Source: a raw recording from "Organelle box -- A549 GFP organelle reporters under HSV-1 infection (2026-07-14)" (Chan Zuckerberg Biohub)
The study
Live A549 human lung adenocarcinoma cells, each well carrying one GFP-tagged organelle marker, are left uninfected or given mCherry-tagged herpes simplex virus 1 (HSV-1) at MOI 3, and imaged by spinning-disk confocal.

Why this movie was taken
It is one field of an infected well (C3) in a systematic collection (32 infected and 18 uninfected fields with this marker), not chosen for what it shows. Top left: GFP, labelled ATG101 (autophagosome formation sites); the name is doubtful, as the pattern matches EDC4 (P-bodies) on other plates and two lines may have been swapped. Top right: label-free phase, one plane. Bottom left: viral mCherry, which fills infected cells, one plane. Bottom right: Hoechst (DNA), one plane. Seven frames, at 0, 3, 6, 9, 12, 15 and 18 h after virus was added; 0.351 µm per pixel. GFP is a maximum projection that may not span the cells' depth. Fluorescence has gamma 0.7 and fixed contrast, and can saturate; bleaching, drift and focus are uncorrected. Cells can move, divide or detach unseen between frames.

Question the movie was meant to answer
After virus is added, do the GFP marker's pattern, cell shape, nuclei and viral mCherry signal change over 18 h, and if so when and in which cells?

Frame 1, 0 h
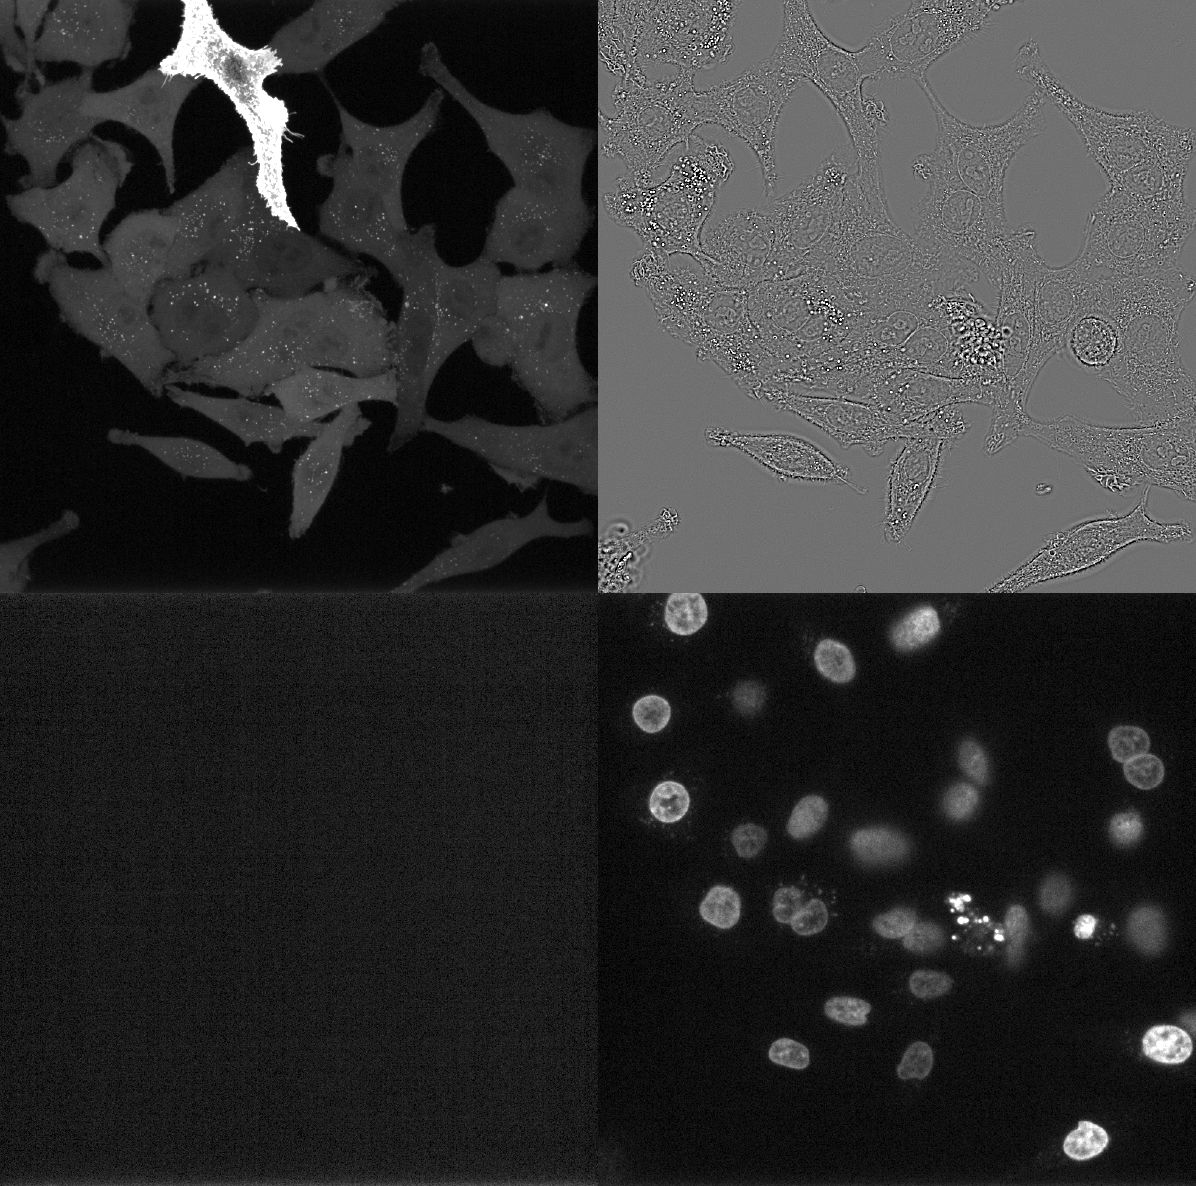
These A549 lung carcinoma cells are in their resting, pre-expression state: well spread, mostly touching neighbours in a loose sheet, with a few spindle-shaped cells at its edge. Most nuclei are smooth ovals, many with dark nucleolar gaps in the Hoechst stain.

The GFP marker is mostly diffuse in the cytoplasm, with scattered small puncta. If it is ATG101, a subunit of the ULK1 complex that starts autophagy, the puncta would be autophagosome formation sites. If it is EDC4, a decapping scaffold, they would be P-bodies, where mRNA is decapped and repressed; the pattern alone cannot settle this. One cell is vastly brighter, probably from overexpression, and its saturation hides any puncta.

From other work, HSV-1 capsids travel to nuclear pores and release DNA, which is transcribed and replicated inside the nucleus. The virus also degrades mRNA through its vhs nuclease, and its ICP34.5 can restrain autophagy, though how much varies with cell type (PMC4403807), so either marker could respond. Here viral mCherry is at background everywhere, as expected before viral genes are expressed; this does not show which cells have taken up virus.

Two bodies already look dead or dying: a granular mass with fragmented DNA, and a rounded cell with a compact, bright nucleus. Such early damage cannot be credited to viral replication.

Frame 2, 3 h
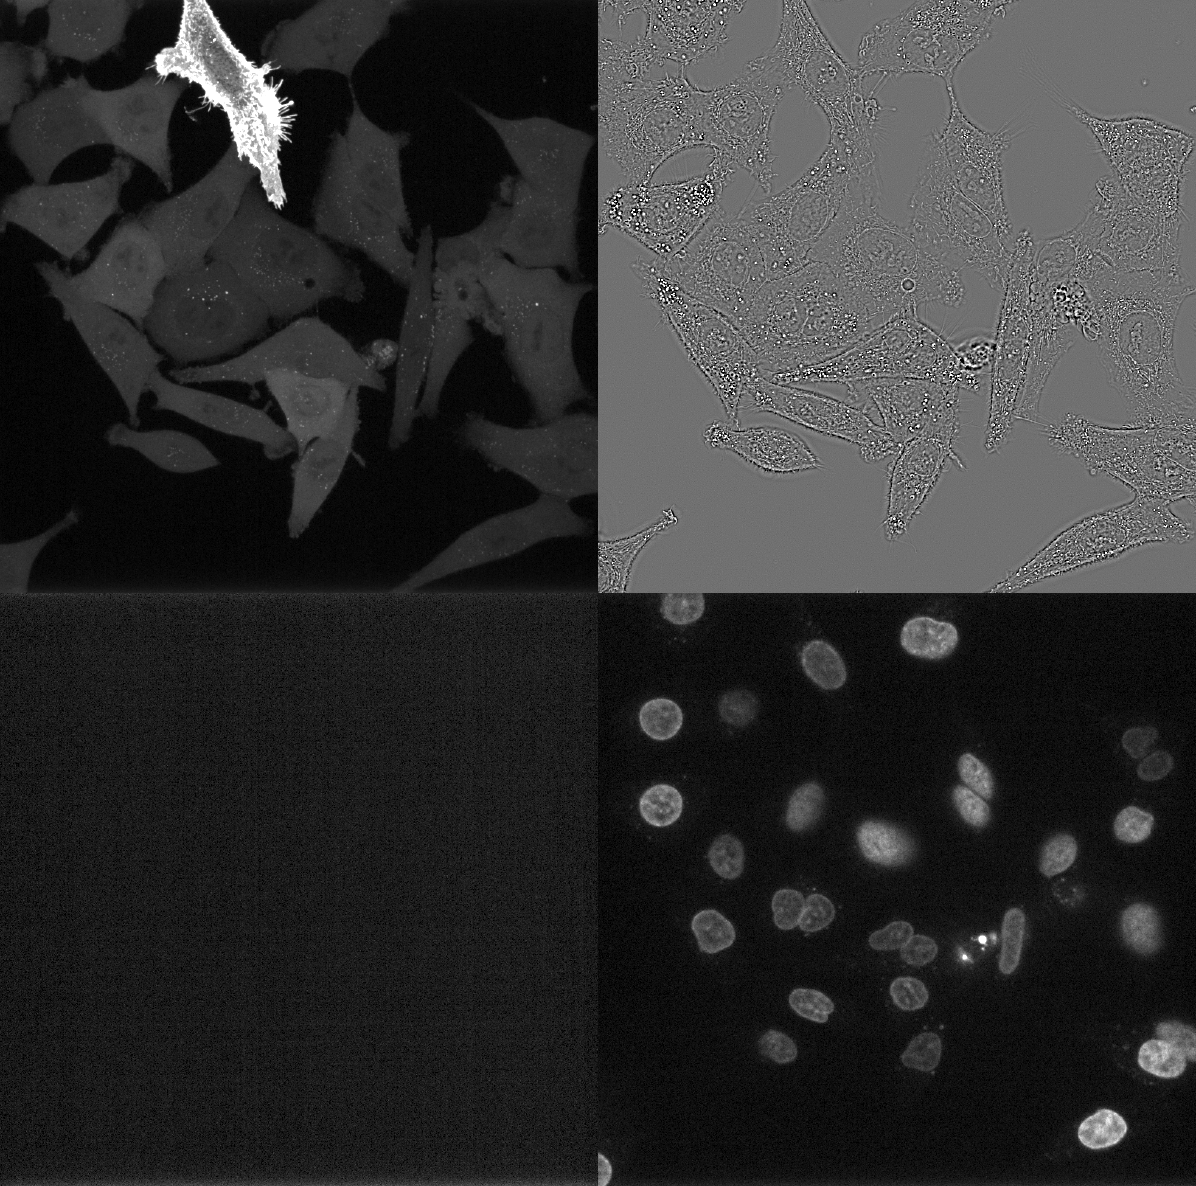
The living cells are still before detectable viral mCherry, but their GFP marker has become more even: bright cytoplasmic puncta have fallen to about a third of their 0 h density, while one central cell keeps a cluster beside its nucleus. If the tag is EDC4, this would mean fewer or smaller P-bodies; if ATG101, fewer autophagosome formation sites. Incoming virion proteins such as vhs can act this early, but four uninfected fields lose most of their bright puncta over the same 3 h and their diffuse GFP dims too. The drop is therefore not an infection effect here; a response to handling or the start of imaging, or bleaching, is more likely.

Several cells have narrowed and pulled away from neighbours, opening gaps in the loose sheet; the overexpressing cell has shifted and bristles with fine protrusions, probably retraction fibres. Total cell cover has hardly changed, whereas the uninfected cells are already spreading over more ground, so these cells may be failing to spread, though motility alone could explain a single interval.

Nuclei remain intact ovals, with sharper rims that may only reflect focus.

The granular corpse has shrunk to a few DNA fragments. The rounded dying cell is gone, with granular debris and faint DNA specks nearby, so it probably broke up.

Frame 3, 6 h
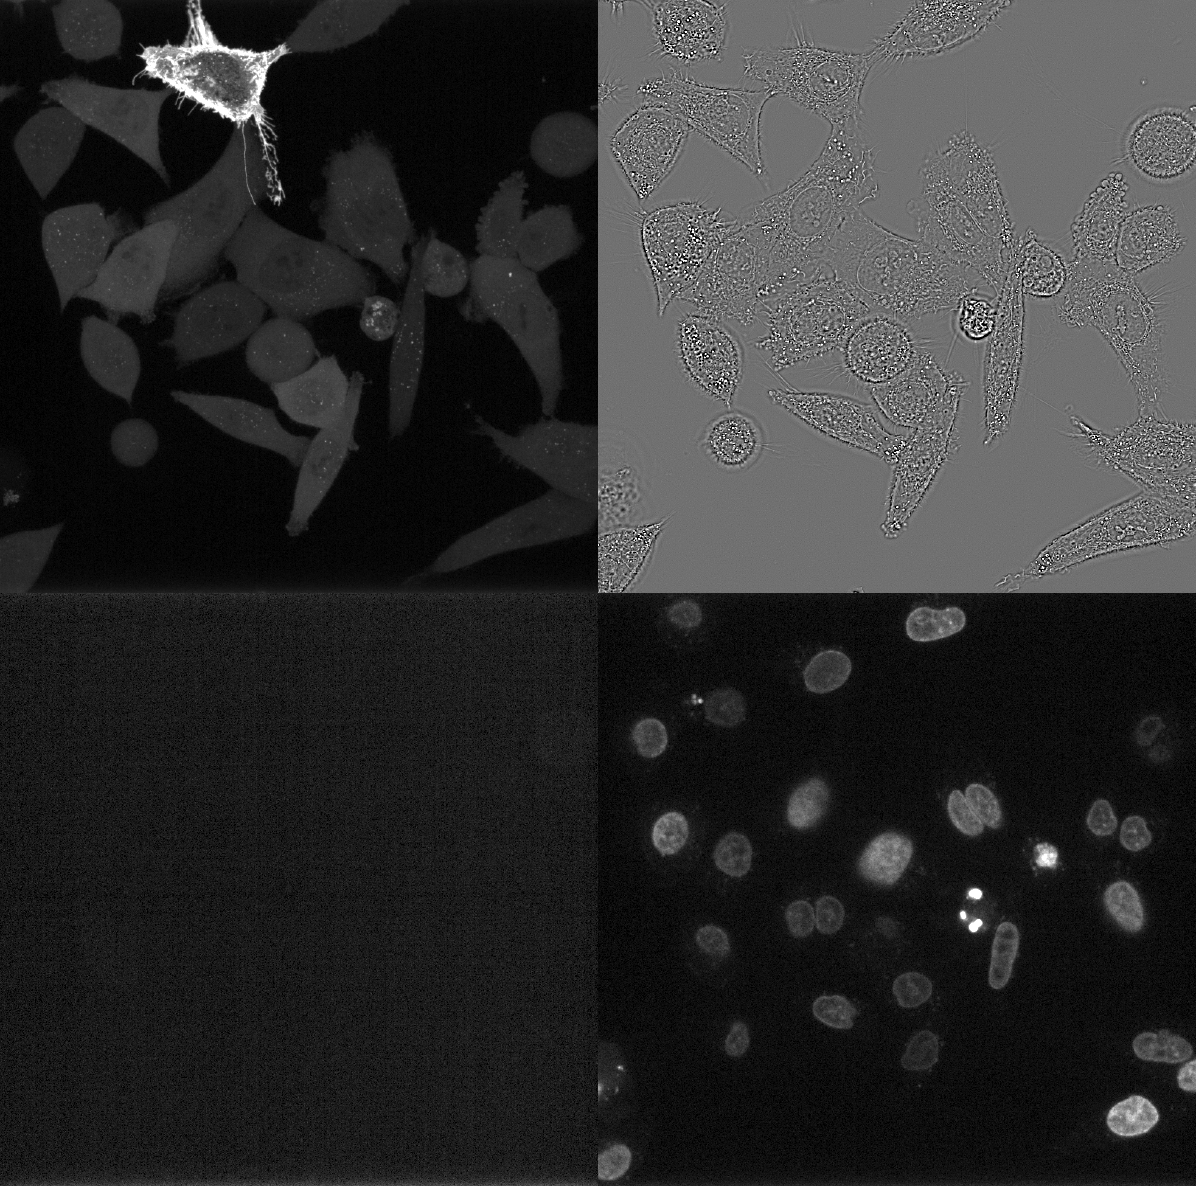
Cells are now losing adhesion and contracting, so the earlier narrowing looks like the start of a wider retraction. Cell cover has dropped from 54% to about 42% of the field, while uninfected fields go on spreading. Several spread cells have become spheres, including the central triangular cell, one at the sheet's margin and a small spindle at its edge. Others have shortened, and the overexpressing cell has left long retraction fibres where it was attached.

Most rounded cells lack condensed chromosomes, so ordinary mitotic rounding is unlikely; some of their nuclei look faint, probably because rounding lifts them out of the plane. One differs: its oval nucleus has become compact and bright, which could be dying or dividing.

Viral gene expression is just reaching detection: the margin sphere and a still-elongated oval cell are very faintly above mCherry background, and other rounded cells are not. From other work, HSV-1 remodels the cytoskeleton and adhesions. The contrast with uninfected cells makes exposure to virus the likely cause of the rounding, which does not wait for visible mCherry.

The central cell's perinuclear puncta have largely dispersed, yet many flat cells keep small puncta, so the marker's loss is neither complete nor uniform. The corpse beside the spindle now shows large DNA clumps, so it is not simply shrinking away.

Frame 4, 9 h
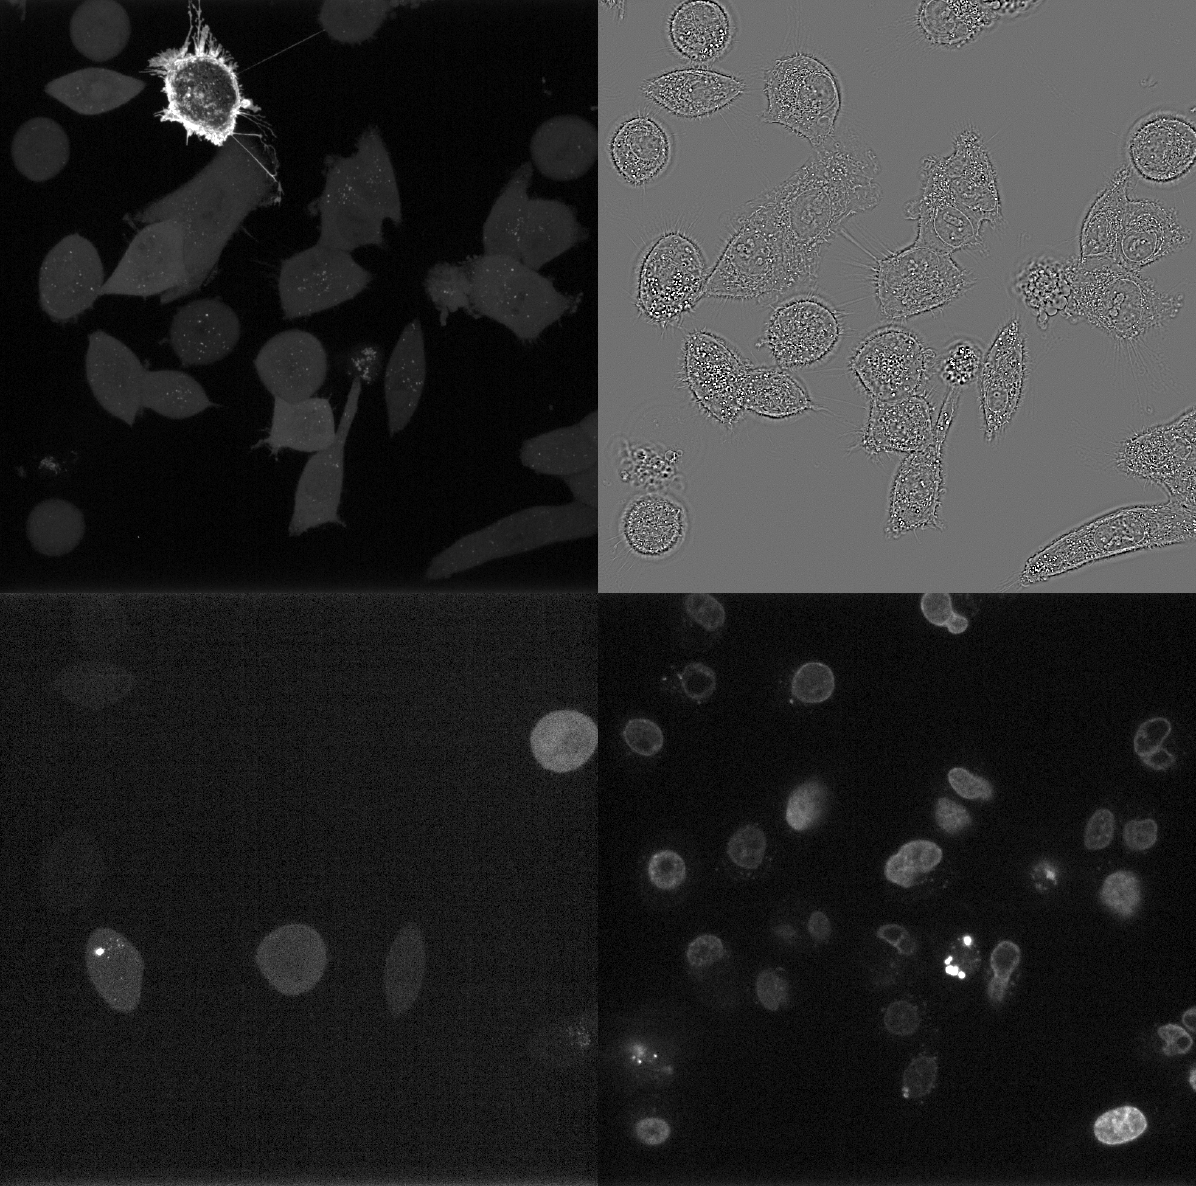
Viral gene expression has now become strong, but unevenly: the sphere at the sheet's margin carries the most mCherry, the central sphere, an oval cell and a spindle carry less, and a few others are barely above background. Other single-cell work likewise finds that the timing and rate of HSV-1 gene expression vary from cell to cell (PMC6570482). The central sphere was already round at 6 h without detectable mCherry, so rounding came first there.

Several nuclei, including both nuclei of the binucleate margin cell and that of the central sphere, now have Hoechst-poor interiors and bright rims, a form absent from four uninfected fields. Expanding viral replication compartments probably push host chromatin outward, as in other cells (PMC6832731). In the margin cell these interiors hold about a fifth more mCherry than the cytoplasm. The oval cell lacks such a hollow nucleus but has a bright mCherry focus overlapping its nuclear region, of unknown nature.

GFP puncta stand out again in many cells, including a rounded cell without detectable mCherry and the positive spindle, partly because the diffuse GFP around them has dimmed; the brightest mCherry cell has few. Puncta therefore do not simply track infection.

Retraction has spread to the overexpressing cell. The cell with the compact nucleus at 6 h has now blebbed and its DNA has broken up, so it was dying, not dividing.

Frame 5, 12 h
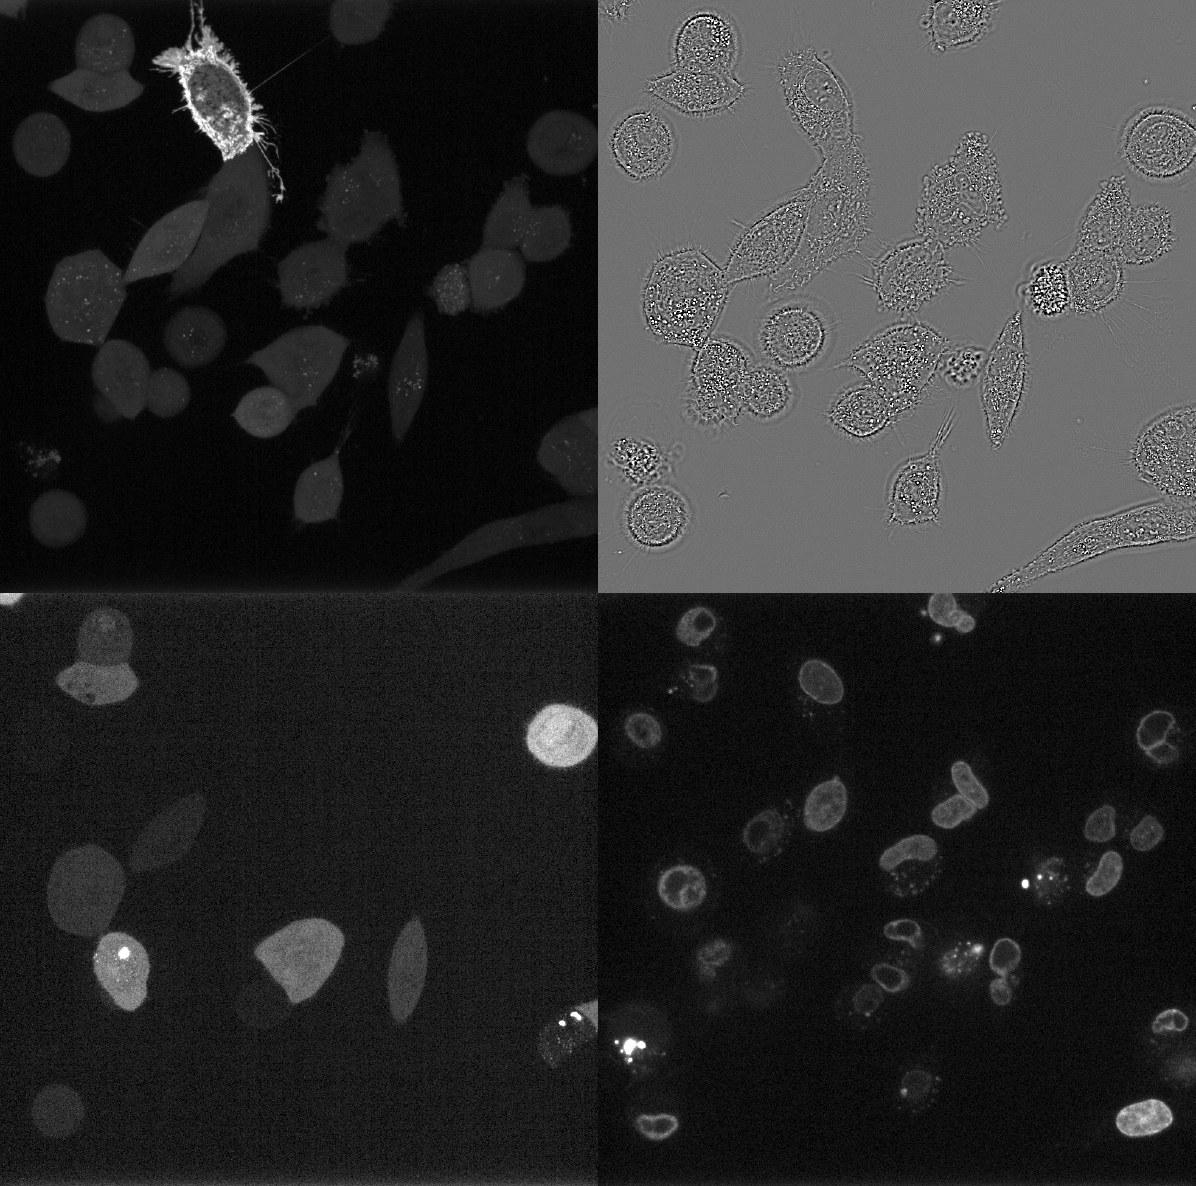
Viral gene expression is ramping up in cells that had already switched on and starting in others. The margin sphere still leads in mCherry, the oval cell and the central cell have risen strongly, and the spindle only modestly. The neighbouring spindle and sphere at the opposite margin have become clearly positive, and several others weakly so. This fits staggered starts within the first infection cycle, though spread between cells cannot be excluded.

Nuclear remodelling broadly follows: many positive cells have Hoechst-poor, rimmed, sometimes lobed nuclei, probably from growing replication compartments. The overexpressing cell and several flat neighbours remain mCherry-negative with evenly stained nuclei.

The central cell has spread again into an angular shape while its mCherry rose, so rounding here is reversible and not a simple one-way step to death. Conversely, the cell beside the granular corpse rounded without detectable mCherry.

GFP puncta persist in the positive spindle, so viral expression does not abolish them. Bright mCherry foci, now also in an edge cell, remain unidentified.

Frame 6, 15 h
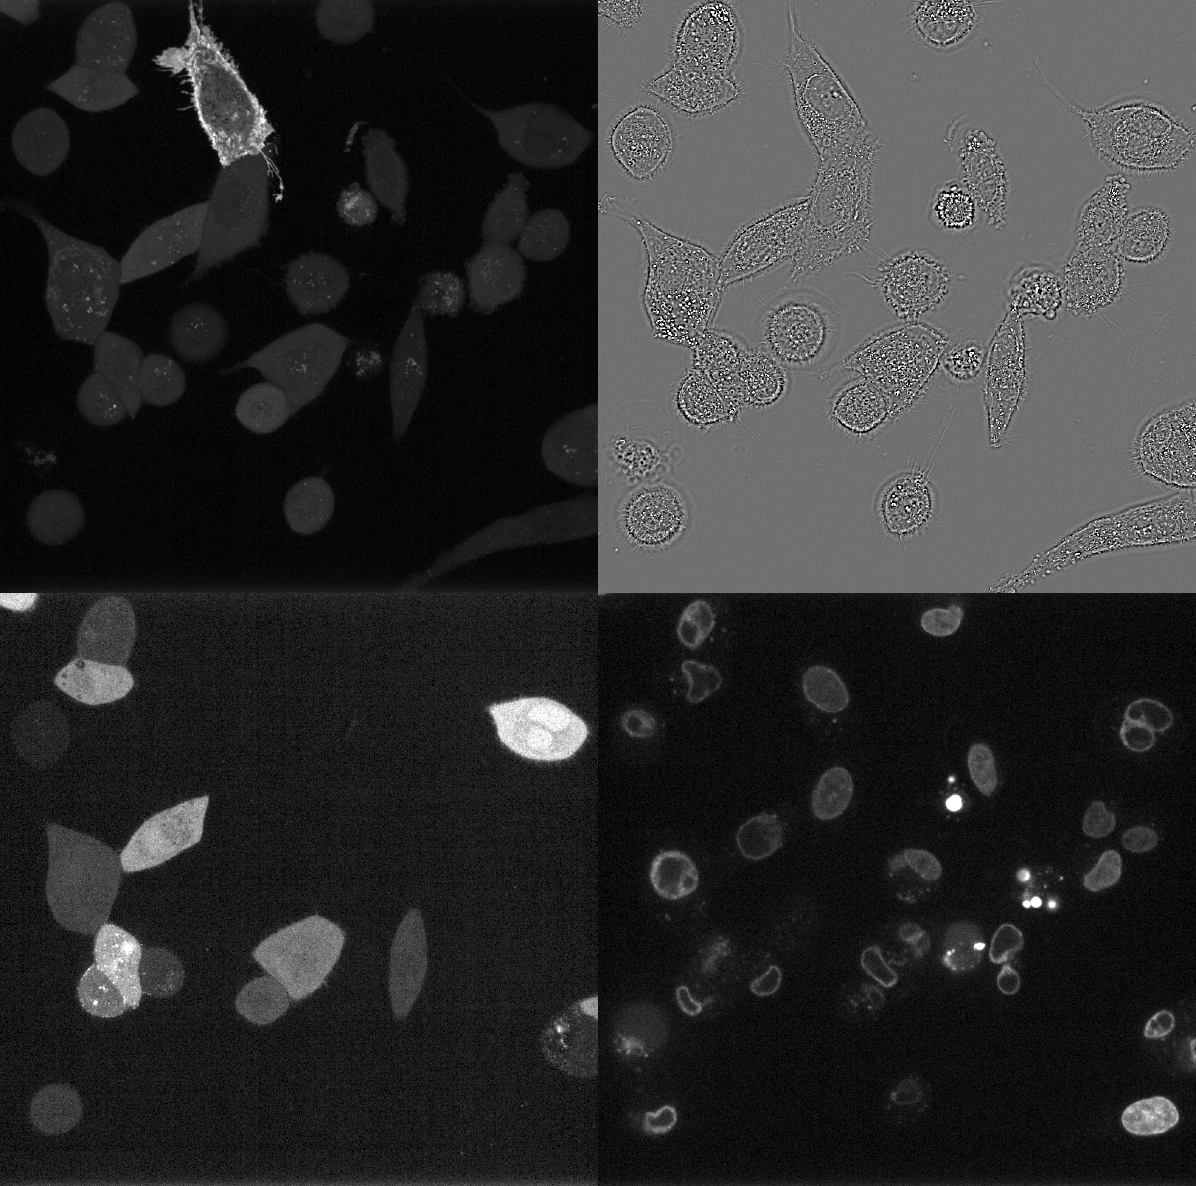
Infected cells keep diverging: late starters are now ramping up fastest, while the central cell and the right-hand spindle have nearly levelled off. mCherry has risen more than tenfold in the spindle beside the large angular cell and about sixfold in the small sphere touching the central cell, both only faint at 12 h. A further cell in the left cluster is now clearly positive, with a bright-rimmed nucleus.

In the leading margin cell, which has two nuclei, both Hoechst-poor nuclear interiors hold about a sixth more mCherry than the cytoplasm, and the newly bright spindle's interior is enriched to a similar degree; only the chromatin-rich flank of that nucleus is dimmer. Probably the viral protein gathers in replication compartments, though mCherry retained in a swollen nucleus, or fewer excluding organelles there, would look similar.

The margin cell and the large left cell have both extended processes, further evidence that rounding is reversible. GFP puncta are coarser and clustered near the nucleus in the left and central cells, so the marker reorganises alongside viral expression.

Death is occurring elsewhere: where two nuclei lay close together, one now sits in a shrunken body with intensely condensed DNA. Neither it nor its surviving neighbour shows mCherry, so undetected infection, bystander stress or unrelated death all remain possible.

